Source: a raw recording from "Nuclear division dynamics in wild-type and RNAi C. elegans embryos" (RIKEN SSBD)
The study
A collection of 3D time-lapse DIC recordings of early C. elegans embryos, either wild type or with one gene silenced by RNAi, made to measure nuclear division dynamics.

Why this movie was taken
It is one recording of the collection, an embryo after RNAi of sel-8 (C32A3.1); wild-type (N2) embryos filmed in the same format are available for comparison. It was not chosen for what it shows and may be uneventful. Imaging is label-free DIC, so there is no fluorescent marker and grey levels do not report any molecule. The six panels are six focal planes of the same embryo, 3.5 µm apart, in reading order; a nucleus can pass from one panel to the next. Scale 0.158 µm per pixel. There are 174 frames, 40 s apart, from 0 to 115.3 min; time since fertilisation is not recorded, and anterior is not marked. Each frame was shrunk and divided by its median brightness, so absolute brightness cannot be compared between frames. In this copy 95 frames are missing and black; these are gaps in the file, not events, and anything happening during them is unseen. The record does not say how strongly the gene was silenced.

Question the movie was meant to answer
When and where do nuclei divide in an early embryo after sel-8 RNAi, and do the timing and arrangement differ from wild type?

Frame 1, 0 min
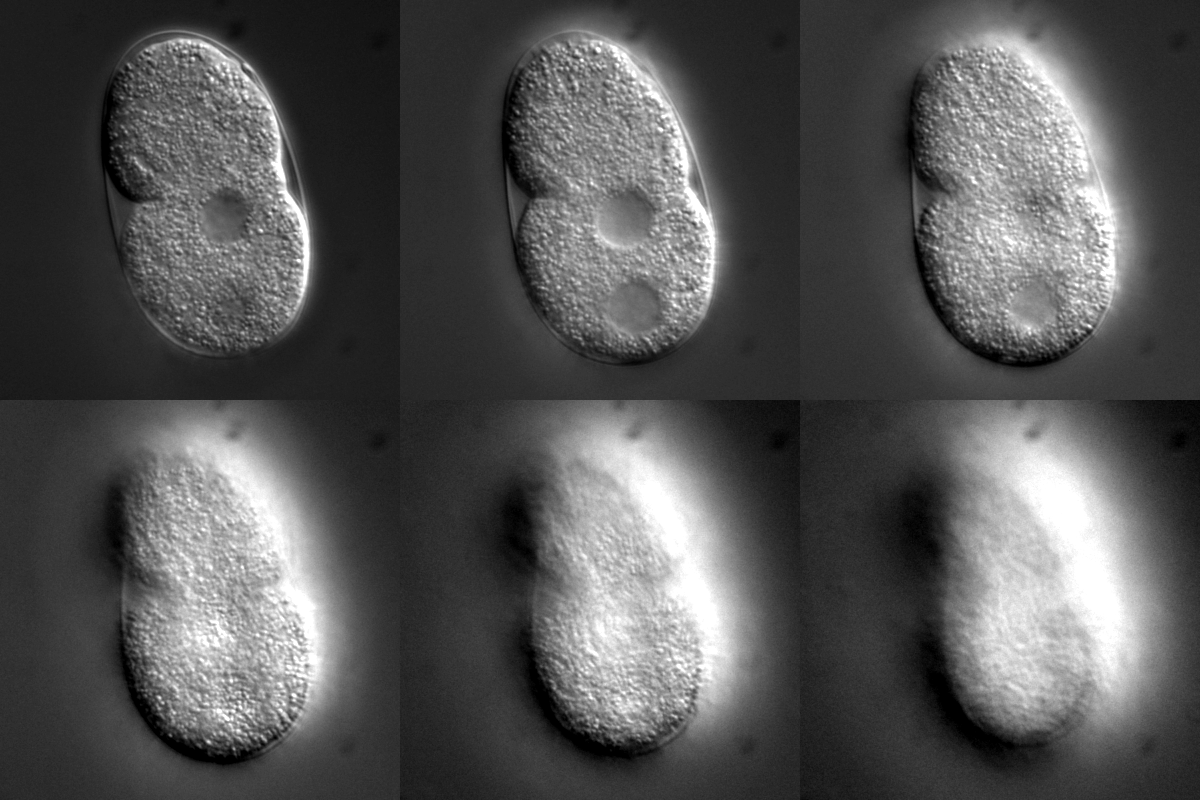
This is a one-cell *C. elegans* embryo caught during pronuclear migration, before its first mitosis. Two smooth, round pronuclei exclude the yolk granules that make the cytoplasm rough in DIC. One lies just beyond the mid-cell constriction, the other near the far pole. Since both are in the same half and no membrane separates the halves, the constriction is most likely the pseudocleavage furrow, a transient product of actomyosin contraction, rather than cytokinesis. The nucleus by the furrow is probably the oocyte pronucleus travelling toward the sperm pronucleus, which would make the lower pole posterior.

Normally, sperm centrosomes cue PAR polarity and their microtubules carry dynein-driven pronuclei together. The joined pronuclei then centre and rotate, and an off-centre spindle divides the zygote into a larger AB and a smaller P1, whose descendants divide on different clocks.

SEL-8 is a Mastermind-like nuclear co-activator that works with LAG-1 in Notch (LIN-12/GLP-1) signalling. Known embryonic Notch signals begin at the four-cell stage, when P2 instructs ABp. The knockdown would therefore be expected to alter later fates more than these first divisions, which rely on maternal machinery. The furrow and pronuclei here look ordinary for this stage, but one frame cannot establish timing.

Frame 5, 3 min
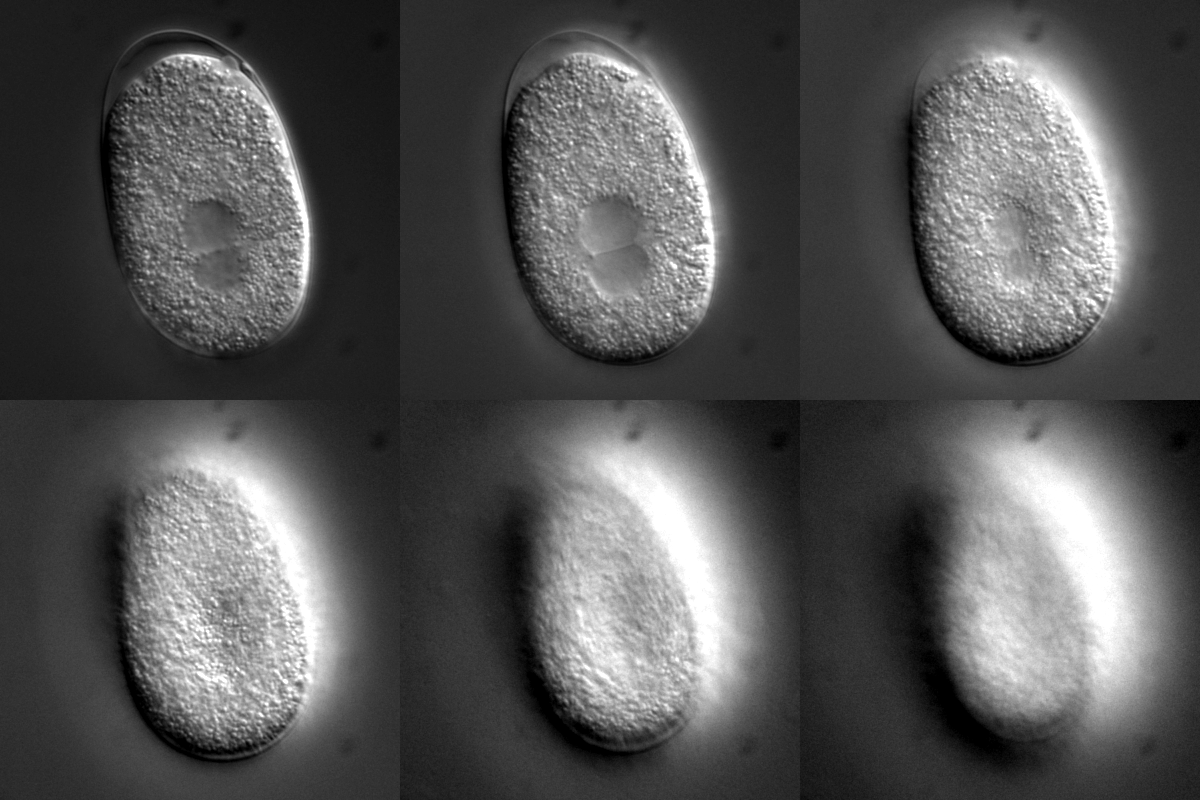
The two pronuclei have met, and the pseudocleavage furrow has relaxed. They now press together along a flat, almost transverse interface, about two-thirds of the way toward the presumed posterior pole, but remain two separate nuclei. The sperm pronucleus, if the poles are assigned correctly, moved about 5 µm forward while its partner shifted little. Dynein on the oocyte pronucleus probably gathers it along sperm-aster microtubules, and the asters also carry the sperm pronucleus inward. Granules beside one end of the interface look radially aligned, as expected around a centrosomal aster, though DIC cannot identify one. With the interface still transverse, the complex has not yet rotated onto the long axis.

The furrow's disappearance without leaving a membrane confirms that it was not cytokinesis. As cortical contraction eased, the sides filled the eggshell and the cell left a gap at the presumed anterior pole, probably by redistributing perivitelline fluid. None of this yet suggests a SEL-8 defect.

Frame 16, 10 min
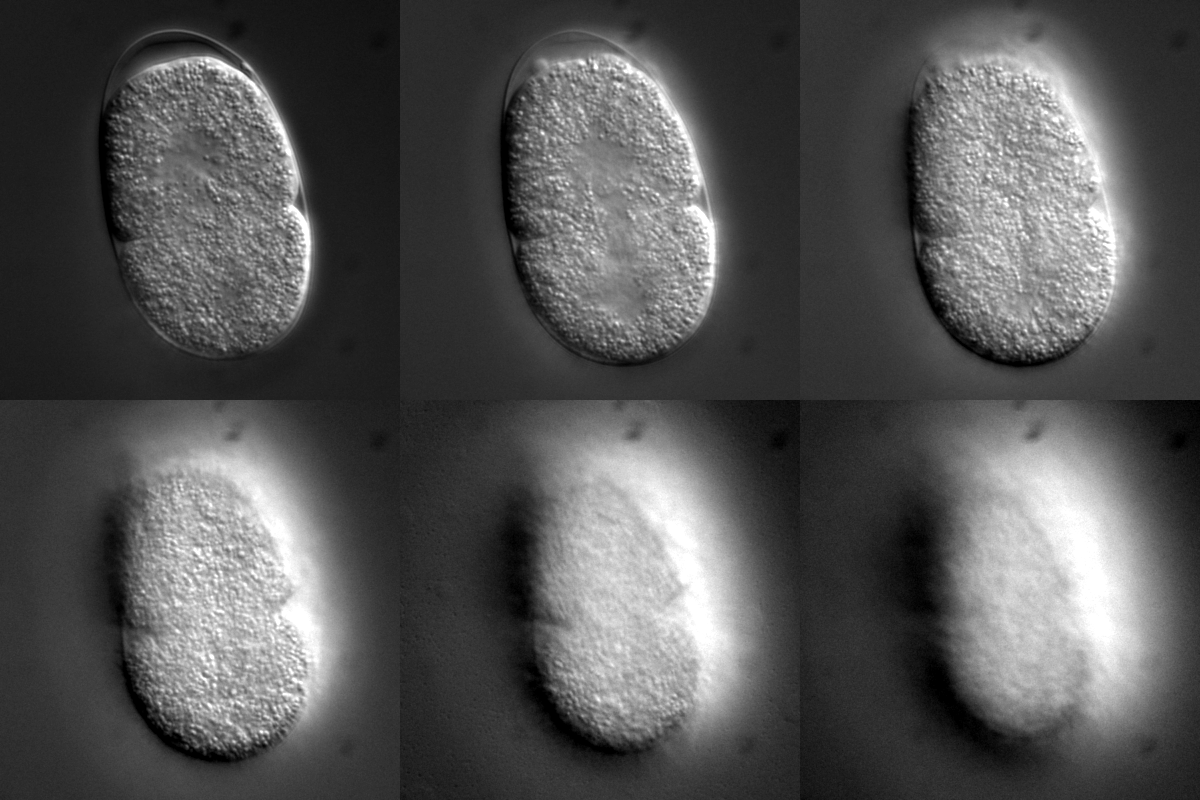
The zygote has gone through its first mitosis and is starting cytokinesis. By 7 min the pronuclear outlines had gone and a yolk-free, elongated spindle region lay near the cell's centre along its long axis. The complex had therefore centred and rotated, and its envelopes had probably broken down. By 10 min the two clear zones around the probable spindle poles are far apart, joined by a thin clear strip, so the spindle is in late anaphase or telophase.

The posterior clear zone sits nearer its pole than the anterior one does, and the furrow cuts in slightly posterior of the middle. This supports the axis assignment and fits stronger posterior cortical pulling, normally by GPR-1/2–LIN-5–dynein. Unlike pseudocleavage, this furrow lies between separating poles, where spindle signals probably activate RhoA and an actomyosin ring. It notches both sides, but no membrane yet crosses the middle. Spindle placement looks ordinary, with no evident sel-8 effect.

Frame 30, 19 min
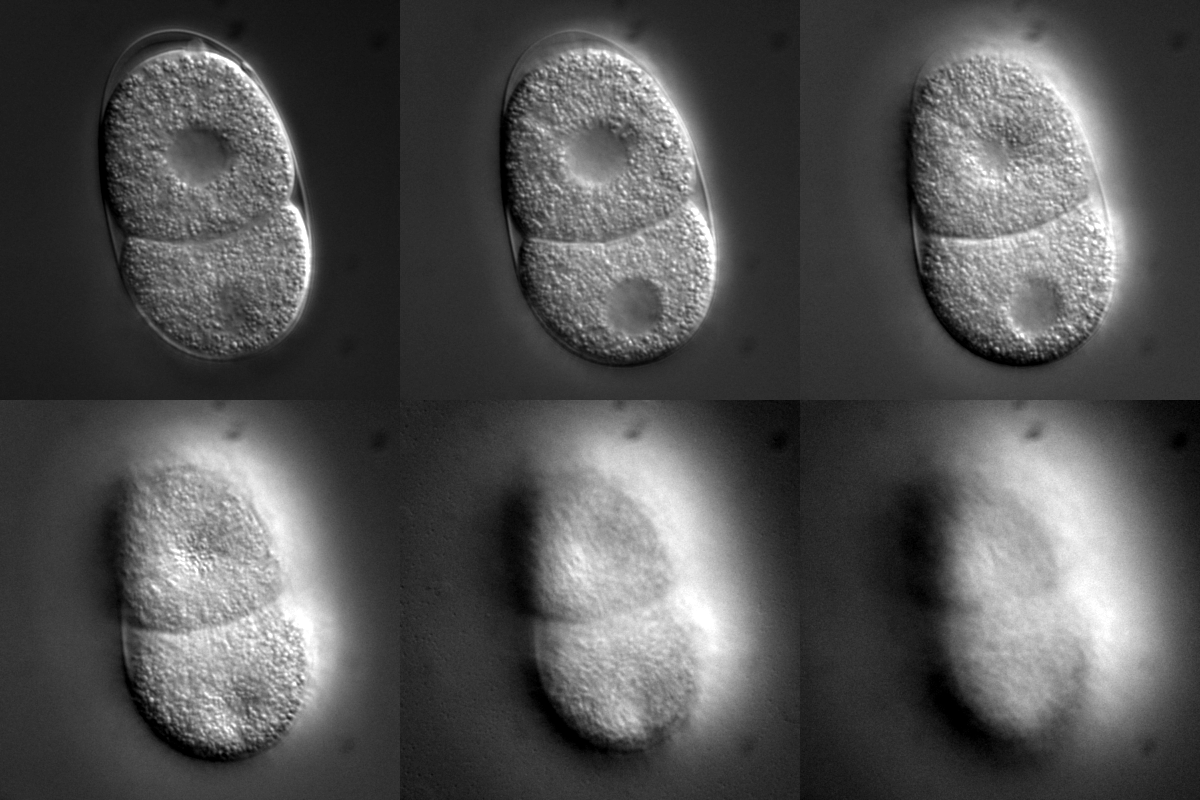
The first division is complete, and both daughters have passed through telophase into a short interphase. By 13 min a continuous membrane separates the larger AB from the smaller P1, and each cell holds a small nucleus. The nuclei then swell as they import protein and decondense their chromatin. AB's nucleus moves from beside the new membrane to near the cell centre, probably through microtubule forces on its centrosomes, and becomes the larger of the two. P1's stays posterior and off to one side.

Both nuclei are still intact at 19 min, so neither cell has visibly entered mitosis. Granules look radially arranged beside AB's nucleus in the deeper planes, suggesting a growing aster and perhaps prophase. AB now bulges into P1, probably because of a difference in cortical tension. In wild type, AB divides about two minutes before P1, owing to more PLK-1/CDC-25 activity and P1's slower, checkpoint-sensitive cycle. AB's larger nucleus fits that lead but does not prove it, and no sel-8 effect is evident.

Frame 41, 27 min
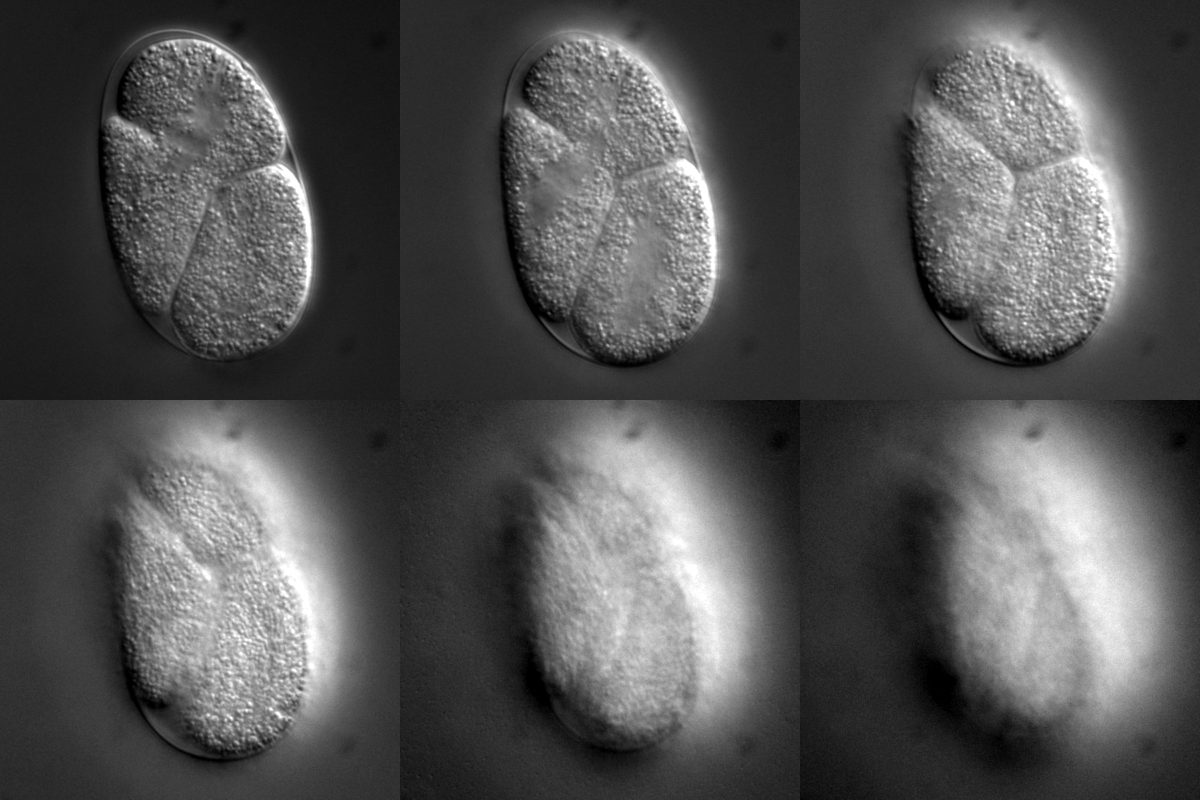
AB has entered mitosis ahead of P1, and its cytokinesis is now under way. By 24 min AB's round nucleus has become an irregular, nearly transverse clear spindle region, while P1's nucleus, moved closer to that cell's middle, is still intact. At 27 min P1 holds an elongated clear zone along its long axis, without a furrow, so its spindle has formed since 24 min. AB's lead fits the usual two-minute delay, though sampling limits its precision.

AB's furrow enters from one side and appears further along in the third plane, while cytoplasm still links the forming ABa and ABp nearer the first planes. AB's division axis is now oblique: ABp has slid along P1 toward the posterior pole. In wild type, this skew arises as the elongating spindle and dividing cell are confined by the eggshell, and it sets the dorsal side on ABp's flank. P1's longitudinal spindle probably follows PAR-dependent centrosome rotation. No sel-8 effect is evident, as expected before P2 signals to ABp.

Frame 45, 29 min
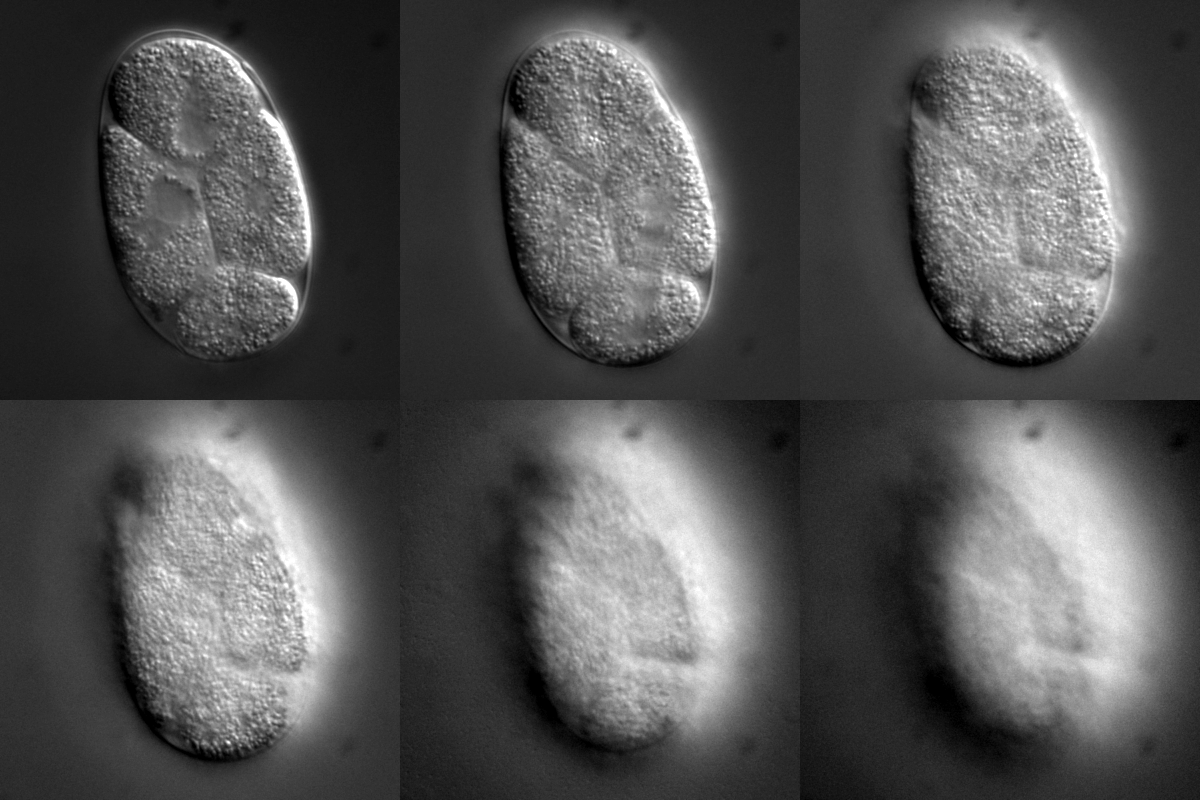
The embryo has reached the four-cell arrangement, with P1 now splitting into EMS and a smaller P2. AB finished first: by 28 min a membrane separates ABa from ABp, while P1 is still one cell with an elongated anaphase clear zone. By 29 min P1's furrow lies much nearer the posterior pole and appears nearly closed, although full separation near P2's clear zone is uncertain. P1's off-centre spindle probably repeats the zygote's PAR-dependent asymmetry.

ABa and ABp already have yolk-free nuclear zones facing each other across their new membrane, so they are returning to interphase ahead of P1's daughters. ABp's rounded border flattens against EMS, probably as cortical tension eases after division.

ABp reaches P2, whereas ABa appears separated from it by ABp and EMS. This is the normal geometry for P2's APX-1 ligand to activate GLP-1/Notch in ABp. Any SEL-8 deficit would probably act afterwards, in the transcriptional response, which DIC cannot show.

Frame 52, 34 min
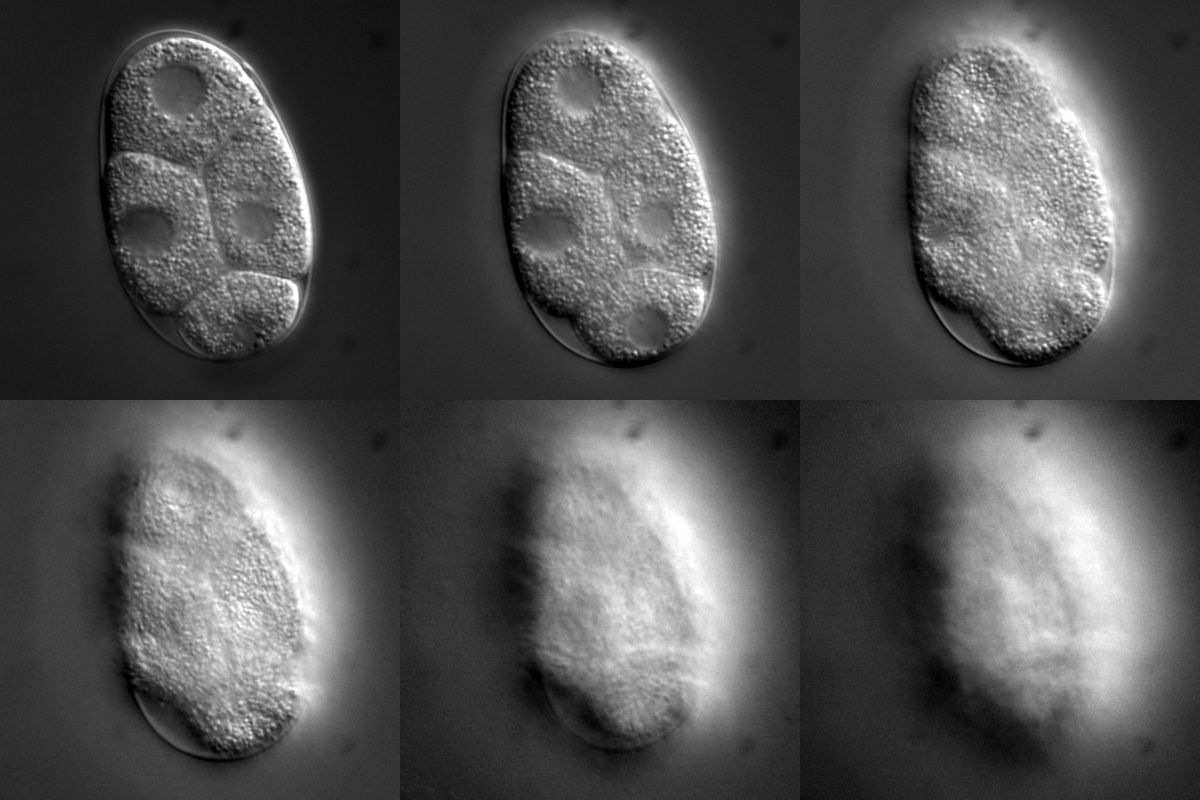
All four cells are now in interphase, with one intact nucleus each, completing the return that ABa and ABp began first. At 30 min EMS and P2 still showed irregular clear zones; by 33 min both have rounded nuclei, probably as envelopes re-formed and nuclear import resumed. The nuclei of ABa and ABp have swollen more and moved apart from their shared membrane toward their cell centres, probably centred by microtubules from their centrosomes. P2's nucleus lies toward the posterior pole, away from EMS.

The cells also settle against one another. ABa spreads back along the dorsal side, so the dorsal end of its border with ABp shifts about 6 µm posteriorly and the deep notch between the two sisters fills in. ABp now bulges slightly into ABa, where ABa had been the rounded one. ABa's border with EMS barely moves, though the shallow outer notch there smooths out. A cleft opens at the outer edge between ABp and P2, probably through changing cortical tension and displaced perivitelline fluid. ABp and P2 still touch deeper in, preserving the contact needed for Notch signalling. SEL-8 would act in the receiving nucleus, so normal-looking contact does not test the knockdown.

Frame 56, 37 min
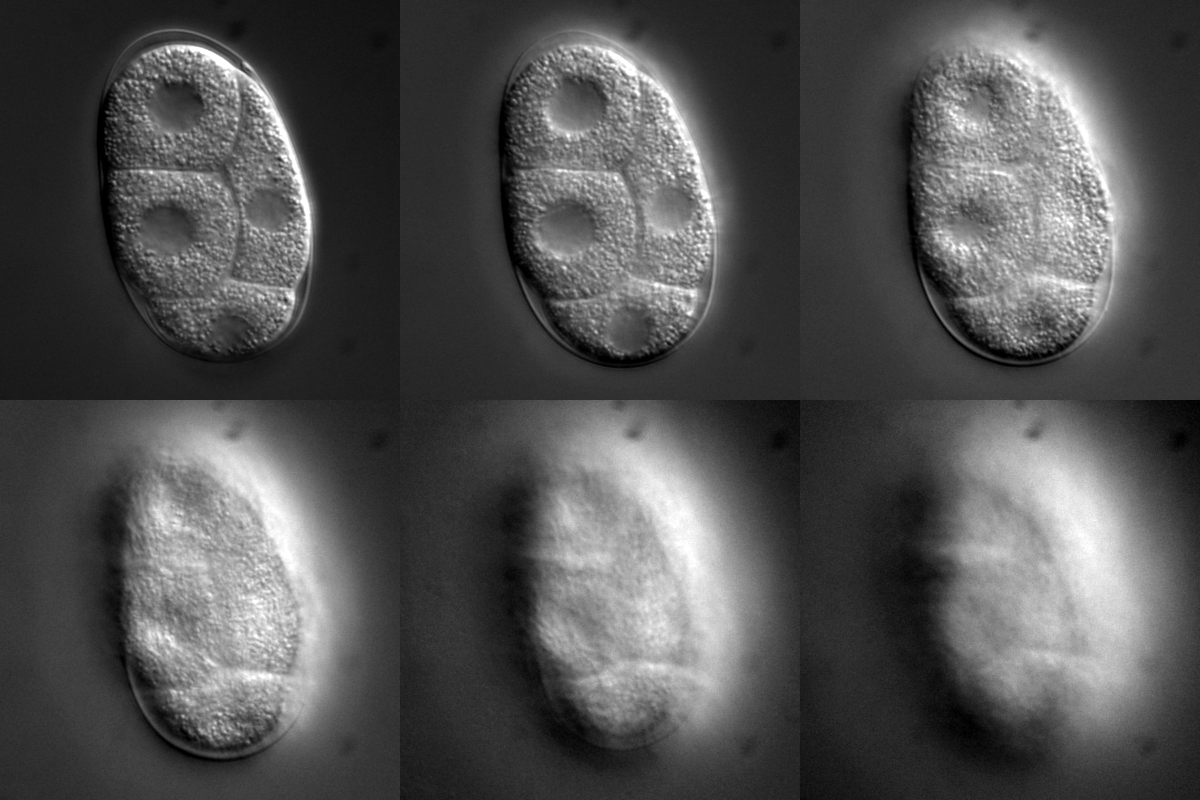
The four cells are repacking while all stay in interphase or, at most, prophase. Most of the change comes after 35 min: P2 spreads across the posterior pole beneath ABp, closing the outer cleft and giving ABp and P2 a broad contact. EMS meanwhile pushes about 5 µm anteriorly along ABa's ventral flank, its nucleus moving slightly the same way, while ABa keeps the dorsal ground it had gained. ABp's bulge into ABa has flattened into a nearly straight border. ABa and ABp are probably rounding and stiffening their cortices as mitosis nears, while softer EMS and P2 fill the remaining space. A gap reopens at the anterior pole as fluid leaves the cleft.

ABa and ABp have the largest nuclei, and cytoplasm flanking them is clearing in deeper planes, probably around growing centrosomal asters. Their envelopes look intact. EMS and P2 nuclei remain smaller, which fits the AB cells dividing first. No sel-8 effect is evident.

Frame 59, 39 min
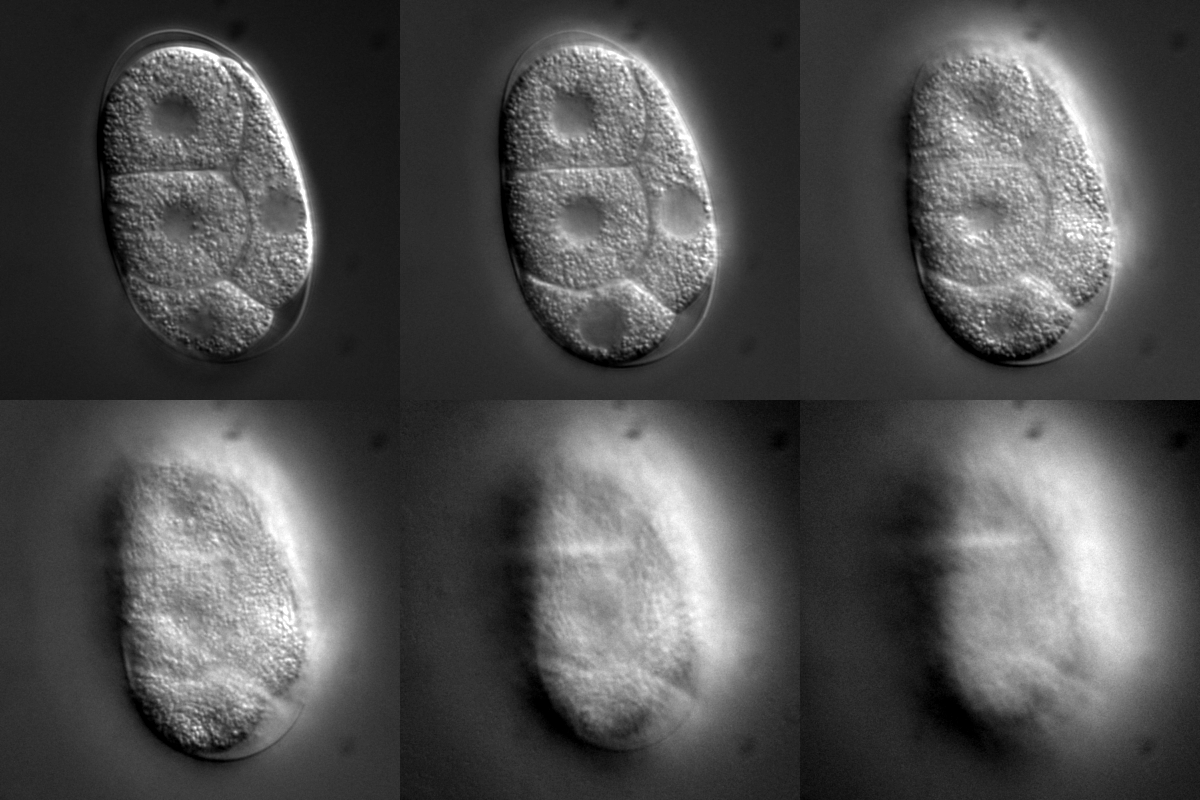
ABa and ABp have probably entered mitosis, while EMS and P2 still lag in interphase or prophase. The large, smooth AB nuclei have become smaller clear zones with ragged edges, as expected when the envelopes break down and yolk granules press in around a forming spindle. ABp's zone has moved toward its cell centre. Neither zone is elongated and no furrow is visible. With all four cells lying side by side in this view, the left-right axis runs roughly through the focal planes, so normally oriented AB spindles would be seen nearly end-on; DIC cannot show the axis directly yet. EMS and P2 retain rounded nuclei, with EMS's especially distinct.

ABp now bulges into EMS, consistent with mitotic rounding and cortical stiffening. P2 shifts toward ABp's flank and wedges between ABp and EMS, opening a fluid-filled cleft at the ventral EMS–P2 edge. Both cells still touch P2, preserving contact for Notch signalling to ABp and Wnt/Src signalling to EMS. The AB-first order looks normal.

